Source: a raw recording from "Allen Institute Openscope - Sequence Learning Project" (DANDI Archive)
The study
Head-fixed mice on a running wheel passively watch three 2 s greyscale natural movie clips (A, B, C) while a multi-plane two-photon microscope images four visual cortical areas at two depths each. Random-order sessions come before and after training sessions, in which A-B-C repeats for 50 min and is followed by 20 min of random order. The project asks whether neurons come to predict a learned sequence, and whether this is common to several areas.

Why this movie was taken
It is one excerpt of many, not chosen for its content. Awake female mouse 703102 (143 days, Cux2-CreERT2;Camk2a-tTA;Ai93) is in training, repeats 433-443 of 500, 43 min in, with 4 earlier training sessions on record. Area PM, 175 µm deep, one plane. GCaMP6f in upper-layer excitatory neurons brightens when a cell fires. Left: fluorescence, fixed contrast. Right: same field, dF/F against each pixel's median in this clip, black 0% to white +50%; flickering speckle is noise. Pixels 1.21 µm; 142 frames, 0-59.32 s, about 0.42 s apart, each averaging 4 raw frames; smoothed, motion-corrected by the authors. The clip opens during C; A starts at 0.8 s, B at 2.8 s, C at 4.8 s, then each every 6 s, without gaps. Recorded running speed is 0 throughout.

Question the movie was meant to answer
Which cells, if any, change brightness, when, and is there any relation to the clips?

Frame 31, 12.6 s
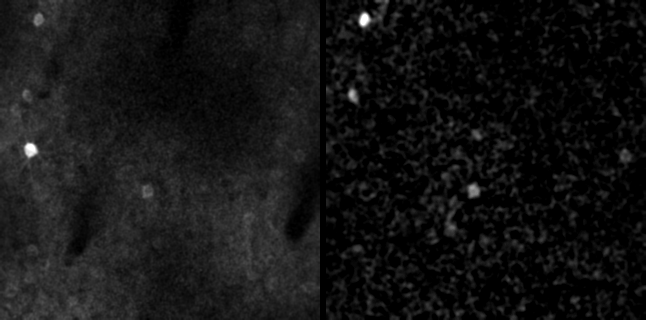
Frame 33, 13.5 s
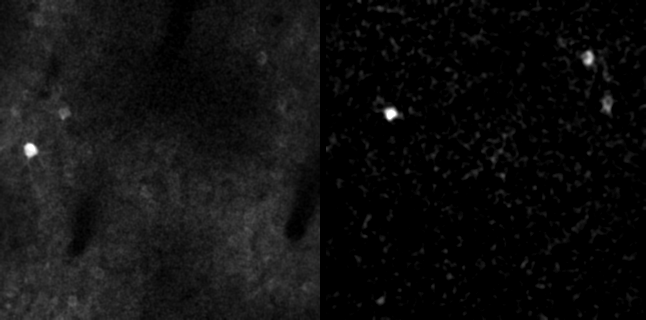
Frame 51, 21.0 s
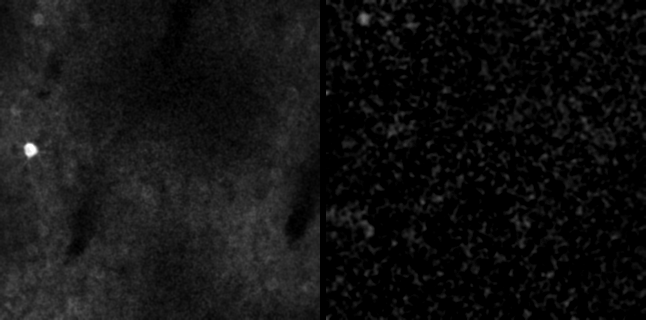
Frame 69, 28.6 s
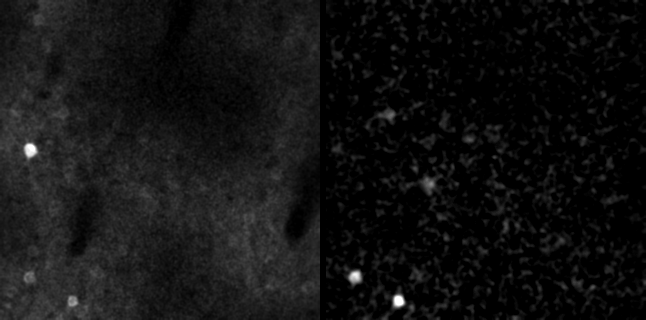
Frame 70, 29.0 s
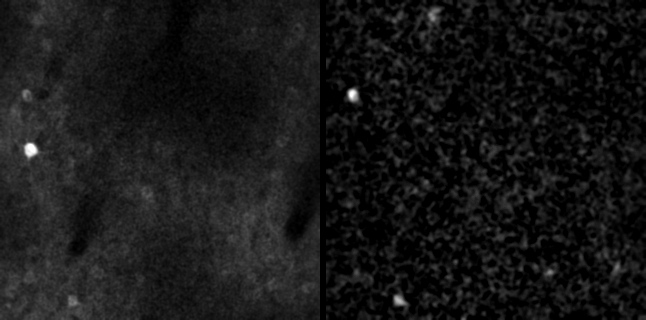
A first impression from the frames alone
One neuron fires in the last part of clips A, B and C, as if timing clip endings. Frames and notes: its rises begin at about 12.2 (C), 14.7 (A), 18.5 (C), 20.6 (A), 26.5 (A), 34.5 (B), 36.2 (C), 38.7 (A), 50.5 (A), 52.6 (B) and 56.4 s (A), nearly all 1.4-1.9 s into a 2 s clip. It fires at three successive endings at 34.5, 36.2 and 38.7 s. Inference: a cell driven by one image feature should prefer one clip. A common phase across three different clips suggests elapsed-time or transition anticipation, a feature shared by the endings, or an intrinsic rhythm near 2 s. It skips many endings and favours A, so content probably contributes.

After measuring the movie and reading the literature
One neuron fires near all three clip endings
One neuron in a mouse's higher visual cortex fired only in the last part of three different film clips in this one-minute excerpt (14 of 14 bursts), but in a shuffled-order recording it responded weakly near the end of all three showings of clip A and not at the end of grey screens, which fits a reaction to picture content better than time-keeping, though the pictures themselves were not examined.

The test that would decide the cause, relating this cell's firing to the images of the clips over the whole session, could not be run. What follows concerns one cell, one mouse and three one-minute excerpts.

In posteromedial visual cortex during A-B-C training, one upper-layer neuron fired brief bursts, and all 14 of its separate onsets fell in the last 0.8 s of a 2 s clip (10 of 10 at a stricter threshold). The reader's eleven rises are all there, two of them weak. Strong bursts in A, B and C light the same soma, and 2.0 s is the only period that fits. A stricter shuffle of the intervals is less emphatic, p = 0.0008 to 0.08 by threshold. On day 136 what appears to be the same cell again fired late, 7 of 8 onsets, while the mouse ran, although a bright spot overlaps it and the interval shuffle alone is not significant there (p = 0.10).

Does it time clip endings? Evidence leans against it. C bursts began about 0.3 s earlier than A bursts (4 and 7 events, p = 0.006). In random order on day 149 the late signal was highest in all three showings of A (p = 0.0002), whatever came next, and no other of 160 spots did this. It was not raised late in grey (11) or C. But late B was slightly above grey (p = 0.015) and consistent with its training strength, so only C and grey argue against a clock. These signals are about 5%, from three showings of A.

A cell like this is not unlikely. It was the only one of 19 active cells to fire reliably late in all three clips, and shuffling clip phases yields such a cell in 28% of cases. Published PM and V1 cells carry several movie fields (PMC10619982) with stable timing and variable gain (PMC8397750). The elapsed-time and ramping signals known in PM and V1 (PMC13496207; PMC10849505) occur in grey intervals, where this cell was not raised. Other cells in three of four training movies were slightly more often late than expected (41-44% against 38%), so a shared image event near clip endings remains possible.

Averaging could blur latency but not make a 2 s rhythm; choosing one minute and one cell could exaggerate the coincidence. Seen: late firing in three clips on two days, and late A in random order. Untested: the cause. I favour content tuning, at about 70%. What remains new is small: one PM cell with late fields in three clips. No source paper was found.

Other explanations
1. Elapsed-time signal or slow response to clip onset (about 10%). FOR: 14 of 14 onsets late across three clips, 2.00 s period peak, 7 of 8 late on day 136, late B above grey in random order. AGAINST: late C 0 raised on average and late grey not raised, earlier latency in C. A version needing any movie but not grey is weakened only by C.
2. Learned anticipation of the transition (about 8%). FOR: rises precede the switch, two training days. AGAINST: late A persists with unpredictable successor (3 of 3). Missing test: no pre-training recording of this cell.
3. Shared physical event near clip ends, such as a cut, luminance or motion (about 8%). FOR: in 3 of 4 training movies the other cells' onsets are slightly more often late than expected (41, 44 and 44% against 38%; the fourth 23%), and several other cells are mainly late (3 of 18, 7 of 21, 3 of 29, 12 of 41). Not tested against images.
4. Intrinsic rhythm near 2 s (about 2%). AGAINST: same clip phase on two days, phase kept after pauses of up to about 12 s, none in grey.
5. Artefact: alias, drift, neighbour, running (about 2%). AGAINST: fixed footprint, flat ring, period scan, other cells locked at other phases, speed 0 in main and running on day 136. Day 136 itself may mix two sources.

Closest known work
Nearest: PMC10619982 (opened in part), Mega-scale movie-fields: same, multi-peaked movie tuning in mouse visual areas including AM-PM, also in immobile animals, selectivity in visual areas surviving frame scrambling. Differs: one continuous 30 s movie. What is left as new: one PM cell whose fields fall at nearly the same late phase of three separate clips, seen on two training days.
PMC8397750 (opened in part): V1 neurons usually have several episodes, stable in time but unstable in gain over weeks. Differs: V1, one clip, no sequence.
PMC13496207 (opened in part): PM and parietal layer 2/3, passive viewing, elapsed-time code and ramps without prediction. Differs: audiovisual flashes and grey gaps, ramping classes.
PMC10849505 (opened in part): learned sequences in V1 layer 2/3; end-of-grey ramps present before training. Differs: V1, cells not tracked across days.
PMC12803279 (not opened, search opening only): global context in V1.

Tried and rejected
Could processing have made it? Averaging four raw frames (0.42 s) blurs latency by up to about 0.4 s and limits the A-C difference, but cannot create a 2 s period: the scan peaks only at 2.0 s and neighbours lock at other phases. dF/F scaling is not the source, as the raw panel shows the rises. Excerpting matters most: one minute of a 50 min block, 10 repeats and a hand-picked cell; chance of such a cell is 28%. Neighbour leak on day 149: r -0.12. Second source: rejected for the main movie, not for day 136. Cell at (72,300): two clip-specific fields, B+1.80 and A+0.40, not a boundary cell. Withdrawn from my first version: 'no late response in B' in random order, 'no field-wide late peak', and ISI p = 0.0003. Not measured: clip images, eye movements, pupil.

